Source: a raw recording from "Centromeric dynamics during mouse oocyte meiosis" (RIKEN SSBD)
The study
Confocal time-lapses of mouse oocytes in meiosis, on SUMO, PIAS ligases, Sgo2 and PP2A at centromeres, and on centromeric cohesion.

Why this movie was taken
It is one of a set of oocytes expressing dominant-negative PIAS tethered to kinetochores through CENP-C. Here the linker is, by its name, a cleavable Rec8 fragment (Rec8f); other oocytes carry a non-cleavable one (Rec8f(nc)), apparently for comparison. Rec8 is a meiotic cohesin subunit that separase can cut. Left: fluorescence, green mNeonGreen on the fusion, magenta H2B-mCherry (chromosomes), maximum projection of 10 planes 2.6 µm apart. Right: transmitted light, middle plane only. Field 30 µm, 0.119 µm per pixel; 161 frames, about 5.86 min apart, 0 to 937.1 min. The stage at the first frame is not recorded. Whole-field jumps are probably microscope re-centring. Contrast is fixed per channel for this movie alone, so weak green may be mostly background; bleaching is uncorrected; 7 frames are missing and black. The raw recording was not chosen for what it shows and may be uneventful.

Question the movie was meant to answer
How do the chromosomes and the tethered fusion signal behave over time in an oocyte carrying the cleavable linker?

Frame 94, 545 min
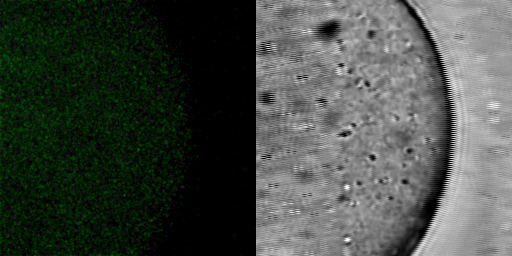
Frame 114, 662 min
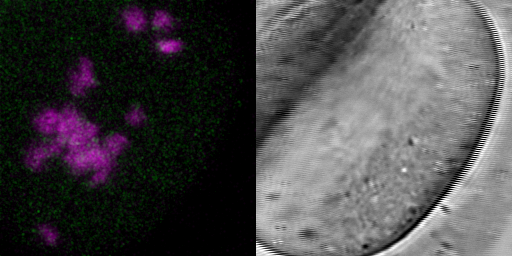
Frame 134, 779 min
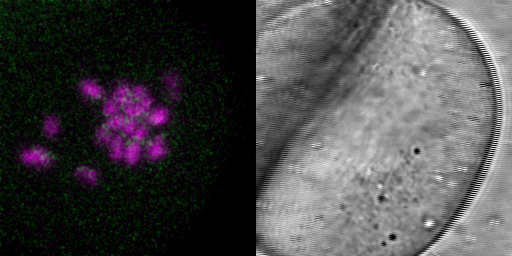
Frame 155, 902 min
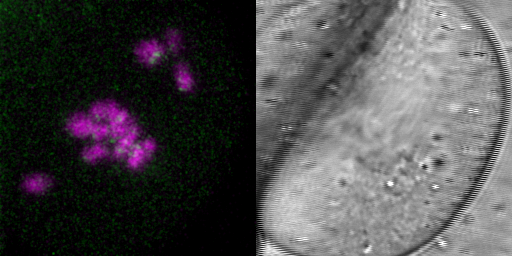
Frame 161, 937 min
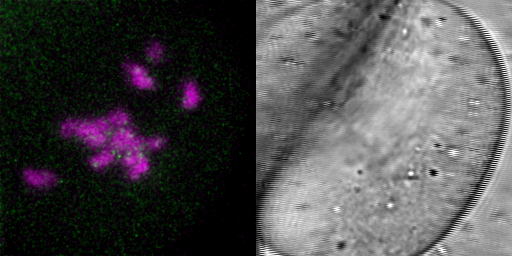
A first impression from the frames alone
The whole meiosis II-like complex turns through most of a circle and then stops. From about 697 to 850 min, chromosomes on opposite sides of the main group travel round it in the same sense, through roughly 280-330°, while the crease between lobes keeps its direction. Opposite outliers keep their relative positions, so an intact spindle frame probably rotates. The rate is uneven, fastest at 720-750 min, and the turn ends with the axis along the lobe's long direction. An uncaptured spindle turned by cytoplasmic flow or cortical microtubule contact, then trapped by cell shape, could do this. Such a large turn in an arrested complex is not explained by the background.

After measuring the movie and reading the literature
Egg chromosome complex tumbles almost a full circle
In one of six mouse eggs examined, the second-division chromosome complex turned largely as a unit, and partly end over end, through most of a circle in about two and a half hours while the cell outline stayed still; what turned it is untested.

The tests that would settle the cause (3D tracks, spindle and actin markers, inhibitors, faster imaging) cannot be run on this movie. The motion is seen; its mechanism is not. It is one event in 1 of 6 oocytes examined.

The oocyte first divides almost equally, at about 420 min. When the field finds chromosomes again, they lie in a large lobe as a main group with unaligned chromosomes at both ends, the layout of a bipolar second-meiotic spindle still congressing (inference).

From about 685 to 855 min this arrangement turns clockwise. The outlier cluster sweeps about 325° round the main group, and the opposite outliers sweep with it for the first 190-195°. Cross-correlation of the main mass alone gives about 190°; synthetic rotations were recovered exactly. The crease between lobes stays at 125-134°, so neither field nor cell is turning.

Three details of the first reading need correcting. First, the motion is partly a tumble in depth: outlier distance halves at 738 min and the plate opens nearly face-on before closing. With a rigid arm the axis travels about 270°, and part of the speed peak is projection. Second, the axis began along the lobe's long direction and ended 13-26° off it, so trapping in a new orientation is not shown. Third, chromosomes exchange between plate and poles after about 785 min, so the last part of the turn rests on fewer markers.

Whether cytoplasm turns too is unresolved. With chromosomes masked out, transmitted-light texture shifts +6 to +12° per frame in 5 of 5 pairs at frames 124-128 and about -1° once the complex stops. But masking weakened the overall link (Spearman 0.30-0.44, circular-shift p 0.02-0.07, previously 0.60), the correlations are no higher than in scrambled pairs, and no texture rotation is resolved at frames 129-140 while chromosomes still turn. I put shared rotation in the fast phase at about even odds. Which would drive which is untested.

None of five other oocytes shows such a turn. One cleavable-linker oocyte reorients by 116-136° more slowly, whole-oocyte rotation not excluded; the rest swing less. With 1 of 4 cleavable, 0 of 2 non-cleavable and no untreated control, no link to the tether can be made.

The record has no paper text and searches did not find the paper. Nearest opened, PMC8448345 reports spindle rotation and, under Bi-2536, a spin round the periphery that later stops, in activated anaphase II eggs. What is left as new is one example in a different stage and cell shape.

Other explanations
1. Whole-cell or field rotation. For: microscope jumps occur. Against: crease 125-134° throughout. About 0.03.
2. Spindle turns by itself, by microtubule or cortical contact, in cytoplasm that is still or merely dragged. For: no texture rotation at frames 129-140 while chromosomes turned; weak texture correlations. Against: five agreeing pairs in the fast phase. About 0.5; not separable from flow-driven turning with these data.
3. Chromosomes moving independently (congression) mimic a turn. For: exchange with the plate from about 785 min; core rotation (190°) is less than outlier azimuth (325°). Against: main-mass texture alone turns about 190° and both poles sweep together to frame 134. About 0.05 for the whole turn; a part of the last 120-130° is plausible.
4. Modest tilt exaggerated by projection. For: arm shortens by half, plate opens face-on. Against: projected length never nears zero and the modelled axis path is still about 270°, although that model assumes a rigid arm and one hemisphere. It explains some of the uneven rate, not the turn.
5. Effect of the PIAS(dn) tether or of linker type. Near-full turn in 1 of 4 cleavable-linker and 0 of 2 non-cleavable oocytes, with no untreated control. Untestable.

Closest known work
Nearest opened: PMC8448345 (passages read), activated mouse metaphase II oocytes. The spindle rotates relative to the cortex at anaphase II; with Bi-2536, 10/35 spindles "engaged in a spin around the cell periphery before stopping"; streaming was measured by particle image velocimetry. Same: a meiotic spindle moving persistently in one sense, then stopping. Differs: those eggs were activated, in anaphase and drug-treated, with spindles travelling round the periphery. Left as new: one example of a second-division complex with unaligned chromosomes tumbling through most of a circle in a large lobe, with no activation described.
PMC6680117 (passages read): 3D chromosome tracking in meiosis II; the matched passages concern rotation of single chromosomes.
PMC4966953 (abstract opening only): streaming forces in mouse oocytes; flow can move distant structures; no spindle turn in the part seen.
PMC4725770 (abstract opening only): actin-based spindle centring in the mouse zygote.

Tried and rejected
Patch-based particle image velocimetry at 5.9-min spacing: median correlation 0.54-0.64 against a null of 0.50-0.57, drift search capped at ±20 px; not informative. Granule-cap centroid: erratic with focus and granule entry; no simple roll with the chromosomes, and in frames 118-124 its angle moved the opposite way. Half-annulus first pass: +7 to +10° at frames 120-128, 0 at 129-139 and when stopped. Sector test without a chromosome mask: +12° and +6° in two bands at frames 124-128; its Spearman 0.60 fell to 0.30-0.44 after masking. Signed asymmetry score: Spearman 0.32; mean 0.075 at frames 120-128, 0.035 at 129-140, 0.001 at 146-160. Innermost band (18-48 px) overlaps chromosomes and was not used. Full 3D tracking is impossible from a maximum projection.

